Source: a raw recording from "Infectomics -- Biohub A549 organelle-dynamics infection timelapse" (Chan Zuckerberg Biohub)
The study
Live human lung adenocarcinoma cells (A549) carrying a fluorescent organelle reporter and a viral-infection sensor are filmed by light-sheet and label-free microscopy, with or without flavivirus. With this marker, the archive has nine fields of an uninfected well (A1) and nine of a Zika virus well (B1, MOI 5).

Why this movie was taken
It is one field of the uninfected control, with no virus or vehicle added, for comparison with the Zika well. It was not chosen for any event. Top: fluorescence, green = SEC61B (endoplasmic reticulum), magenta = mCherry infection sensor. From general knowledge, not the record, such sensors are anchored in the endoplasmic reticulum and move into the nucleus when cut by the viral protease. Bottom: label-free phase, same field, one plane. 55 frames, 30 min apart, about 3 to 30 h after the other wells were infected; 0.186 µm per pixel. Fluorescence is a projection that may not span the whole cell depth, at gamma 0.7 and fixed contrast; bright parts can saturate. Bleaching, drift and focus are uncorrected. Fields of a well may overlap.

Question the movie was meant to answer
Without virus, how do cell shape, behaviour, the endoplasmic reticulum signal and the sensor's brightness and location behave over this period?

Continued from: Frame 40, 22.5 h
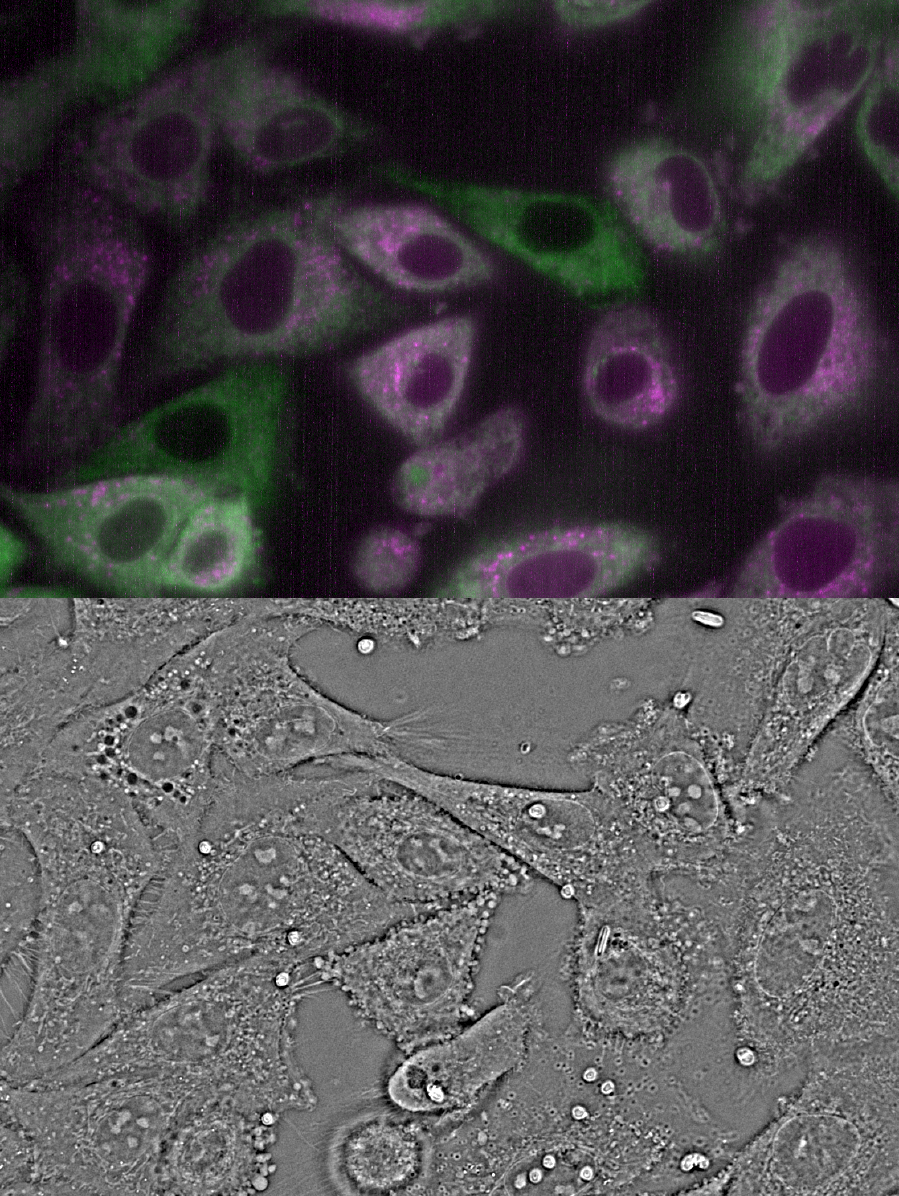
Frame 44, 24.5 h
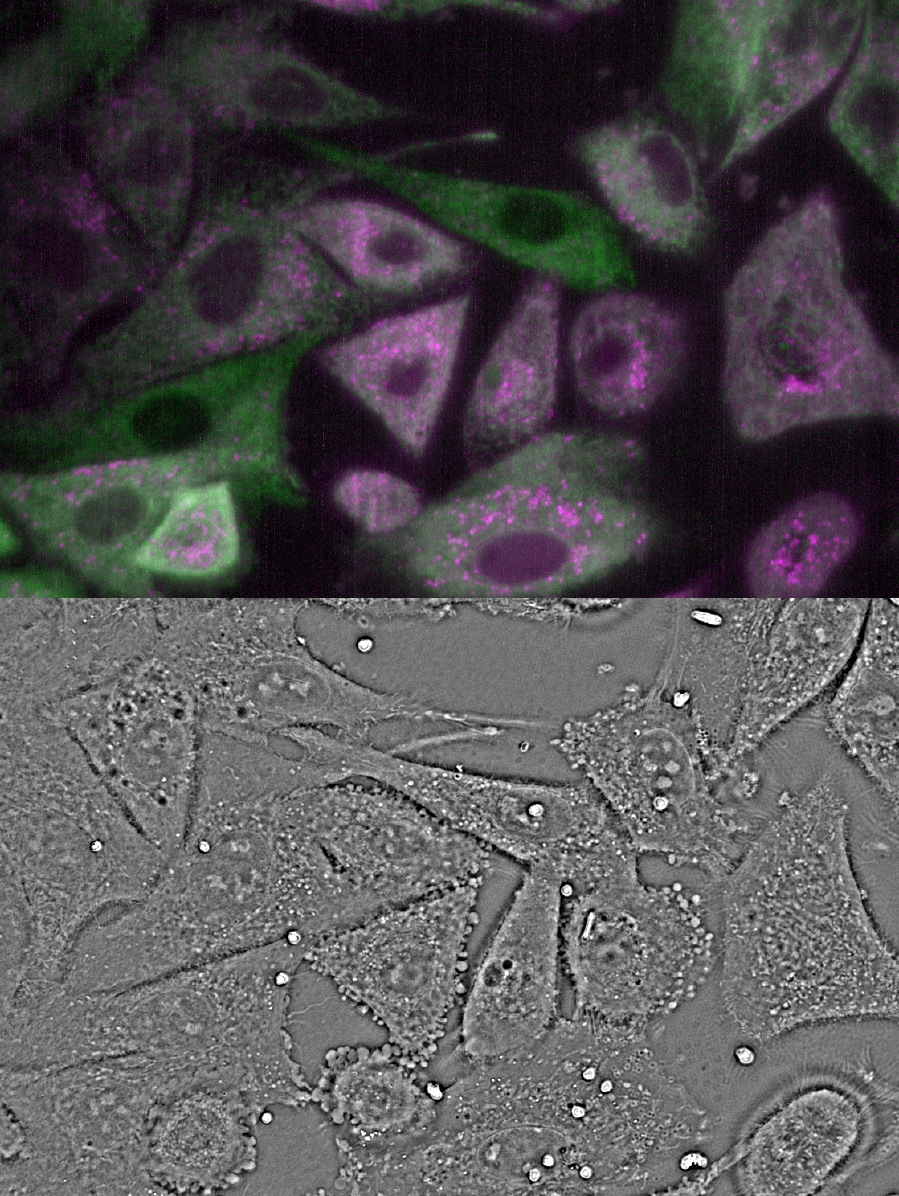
The fifth division looks more secure, while a sixth cell prepares to divide. Both bodies from the second vacuolated cell are re-adhering: the vacuole-bearing one spreads into a tapered shape between its neighbours by 23.5 h, and the sphere starts flattening from 24.0 h. This favours living daughters, though neither shows a clear nucleus, so unequal or failed chromosome segregation remains possible. Beside clustered sensor puncta, the vacuole's green-channel signal fades by 24.5 h.

The cell in the lower corner detaches by 24.0 h into an oval with retraction fibres. Its clear nuclear gap gives way to patchy SEC61B and sensor clumps, probably early mitosis. The large cell above it may follow: its nucleus, smooth at 24.0 h, is patchy by 24.5 h and lost from phase. That fits envelope breakdown, though focus may contribute.

The lower-border cell sends SEC61B-marked ER roughly 15 µm into open space, its puncta dispersing around a stable nucleus. The more compact daughter of the first division comes closest to a false positive: sensor over its nuclear area roughly doubles between 22.5 and 24.0 h. The signal is grainy, with a darker centre, and SEC61B there rises too, so puncta and ER overlying the nucleus of a contracted cell explain it better than freed mCherry. No other interphase nucleus shows cleavage-like sensor gain.

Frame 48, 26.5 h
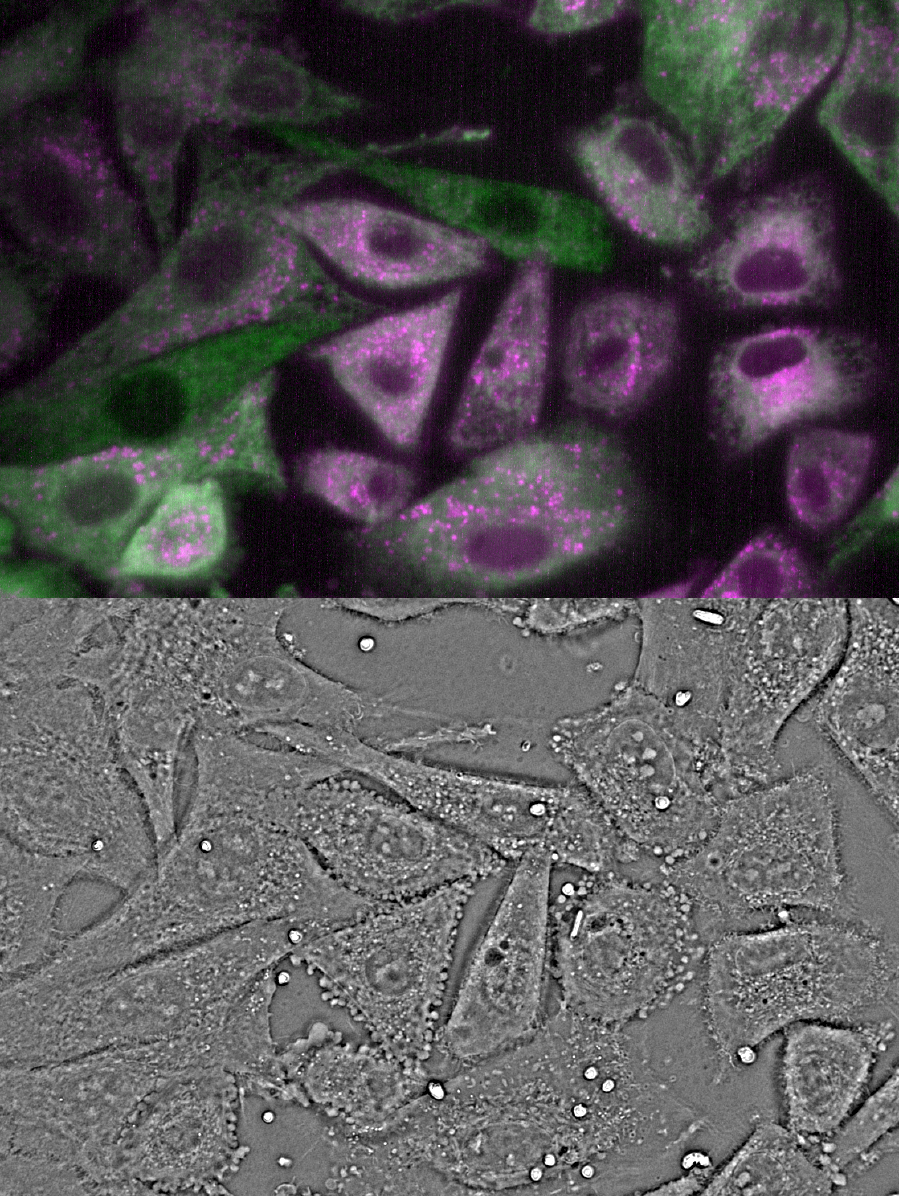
Both suspected divisions are confirmed, the sixth and seventh in this field. The lower-corner cell is two balls by 25.0 h, and these respread with sensor puncta in both. In the large cell above, a bar across the rounded body in phase at 25.0 and 25.5 h fits a metaphase plate. SEC61B is excluded from a spindle-shaped zone around it, as in other human cells, whose spindle sits in a membrane-free zone (PMC9066052). Daughters separate perpendicular to the bar by 26.0 h, and by 26.5 h each has a sharply rimmed, expanding nucleus.

Those nuclei carry about 2.5 times the sensor seen in the mitotic zone, with little SEC61B. A small free mCherry pool, diluted through the cell in mitosis, may re-enter nuclei without virus, though overlying signal could contribute. Over the compact daughter of the first division, sensor has brightened further since 24.0 h, still as puncta and still together with SEC61B, so it remains unlike a smooth nuclear fill.

The former sphere from the fifth division now shows a small nucleus-like gap. Its vacuole-bearing partner still lacks a clear nucleus, so unequal segregation remains possible, and its vacuole is SEC61B-poor again.

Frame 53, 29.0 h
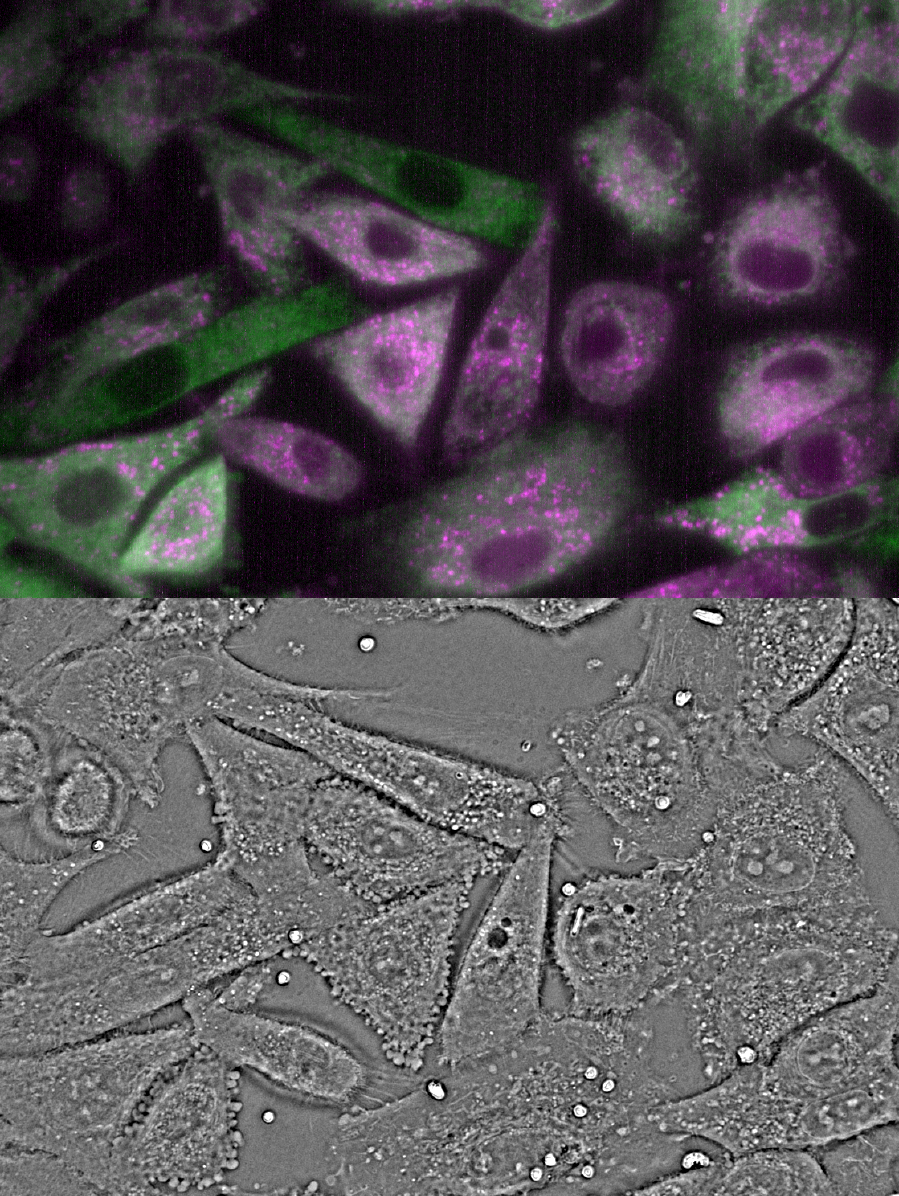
An eighth cell has divided and a ninth probably has, so these uninfected cells are still proliferating late in the film. The flat cell left of the centre has a patchy nuclear area and a retracting margin at 27.5 h, is a ball by 28.0 h, and by 28.5 h is two separated daughters, which then spread with SEC61B-poor nuclei. The sensor-rich cell at the left border contracts by 28.5 h and is two small balls by 29.0 h. Fragmentation remains possible until they respread.

A cell bright for SEC61B and packed with sensor puncta crawls in at the lower corner. Its nucleus is much darker than the evenly tinted ones nearby, so tint differs between cells and focus alone cannot explain it. The seventh division's nuclei stay tinted without progressive gain, which fits a small, steady free mCherry pool rather than ongoing cleavage.

The former sphere now has a clearer nucleus. Its vacuole-bearing partner still lacks an unambiguous one.

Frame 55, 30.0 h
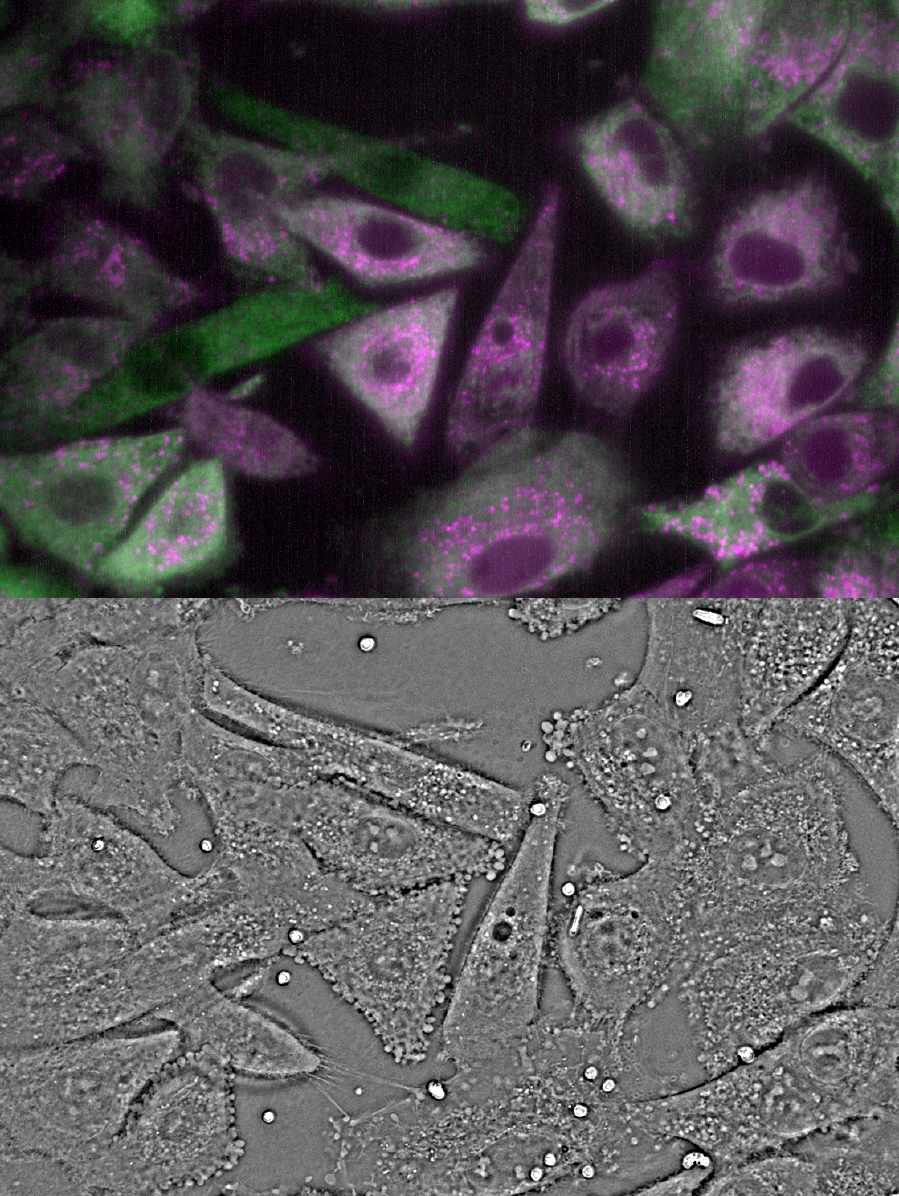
The sensor-rich cell at the left border completed its division, confirming the ninth. One ball becomes a lens by 29.5 h, and by 30.0 h both bodies are flat, with sensor puncta in each. Fragmentation is now unlikely, although neither nucleus is distinct yet.

The former sphere of the fifth division, now a motile spindle, crawled about 7 µm toward the lower-left group, leaving retraction fibres, so this daughter is clearly alive. It crosses a neighbour's SEC61B-marked process, leaving a bright piece beyond it, either severed or simply overlain. In the lower daughter of the seventh division, near the right edge, the indented nucleus moved about 5 µm sideways and became a smooth oval, again suggesting reversible deformation.

Beads 1-2 µm wide gather on the upper-right cell's margin, probably blebs or remnants of edge retraction; its nucleus persists, so they do not establish apoptosis.

Nuclear tint differs between cells but shows no cleavage-like rise. Over the compact daughter of the first division, sensor has fallen back by about half since 26.5 h and remains punctate, unlike mCherry accumulating in a nucleus. Thus, without virus, the ER and sensor remodel with migration and division, while puncta and modest nuclear tint form the baseline. The vacuole-bearing daughter's nucleus remains unresolved.

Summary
These uninfected A549 cells kept crawling, exchanging territory and dividing throughout. As lamellae advanced and tails released, SEC61B-marked ER followed the changing cytoplasm, probably driven by actin and adhesion turnover, which are unlabelled. A notched nucleus smoothed by 10.0 h as its cell threaded between neighbours, so deformation was reversible. Gaps closed locally around 9.5 h and reopened as cells rounded or retracted.

A few fluid-like vacuoles were present in the edge cell at 3.0 h and multiplied by 4.5 h; other cells followed. They are probably macropinosomes, and vacuolated cells still divided. I count nine divisions, completed between 7.0 and 29.0 h. The fifth, at 22.5 h, is less secure because one daughter's nucleus stayed unresolved, although the other daughter crawled actively at 30.0 h. ER surrounded the mitotic interior, was excluded from one spindle-shaped zone (25.0-25.5 h), then rimmed new nuclei.

Sensor occupied the ER and mobile puncta, probably lysosomal, which were shared between daughters, sometimes unevenly. SEC61B in cells fell to about half by 15.0 h and then levelled off, while sensor stayed nearly steady, so cells look more sensor-coloured late without a matching sensor gain.

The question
The movie answers this partly. Shape and behaviour are clear: cells spread, migrate, round and divide without virus (3.0, 7.0, 12.0-13.5, 25.0-26.5 h). SEC61B stays mainly cytoplasmic and nucleus-excluding while reshaping with the cell. Sensor is ER-like plus punctate from 3.0 h, and many nuclei hold a modest, cell-dependent level already at 3.0 h. In the nuclei followed longest that level is flat or slowly declines; tint looks stronger from 7.0 h because SEC61B over the nuclei dims. In one nucleus followed in a Zika field, by contrast, sensor more than doubled by 22 h. The nearest false positive here is the compact first-division daughter: sensor over its nuclear area rose steeply around 24.0-26.5 h, but as puncta, together with SEC61B, and fell back by 30.0 h. Brightness is only partly answered: the SEC61B decline also occurs in two other fields of this well and could be bleaching, focus or expression. The sensor background steps up at 20.5 h, and both channels brighten from 24.5 h, a rise also seen in the sibling fields and so probably at least partly instrumental. One field gives no false-positive rate.

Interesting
1. Sensor tint follows the cell. Sensor-rich cells often have tinted nuclei, whereas the sensor-poor, SEC61B-bright cells stay dark (11.0, 22.5 h). In the second vacuolated cell, nuclear sensor stays near half the cytoplasmic level while SEC61B over the nucleus falls to about a tenth of its own (3.0-20.0 h), so overlying ER cannot explain most of it. A small free mCherry pool could set this baseline; confidence is moderate, because the sensor may be distributed differently in depth. Test with confocal sections, nuclear-to-cytoplasmic ratios, immunoblotting for fragments and a non-cleavable sensor.

2. One large vacuole apparently persisted from 8.0 to 30.0 h and passed to one daughter, whose nucleus remained unresolved. It might obstruct chromosome segregation, or merely hide the nucleus. Persistence is likely, obstruction speculative. Test with a DNA dye, fluid-phase dextran, LAMP1 and macropinocytosis inhibitors.

3. Beads line several cell margins from about 15.5 h onward, around the small sensor-rich cell and freshly divided daughters first, but not clearly at 3.0-11.0 h. They could be blebs, retraction remnants or a response to ageing culture or light. Their appearance is fairly certain, their cause unknown. Test with membrane and actin labels, annexin V, reduced illumination and fresh medium.

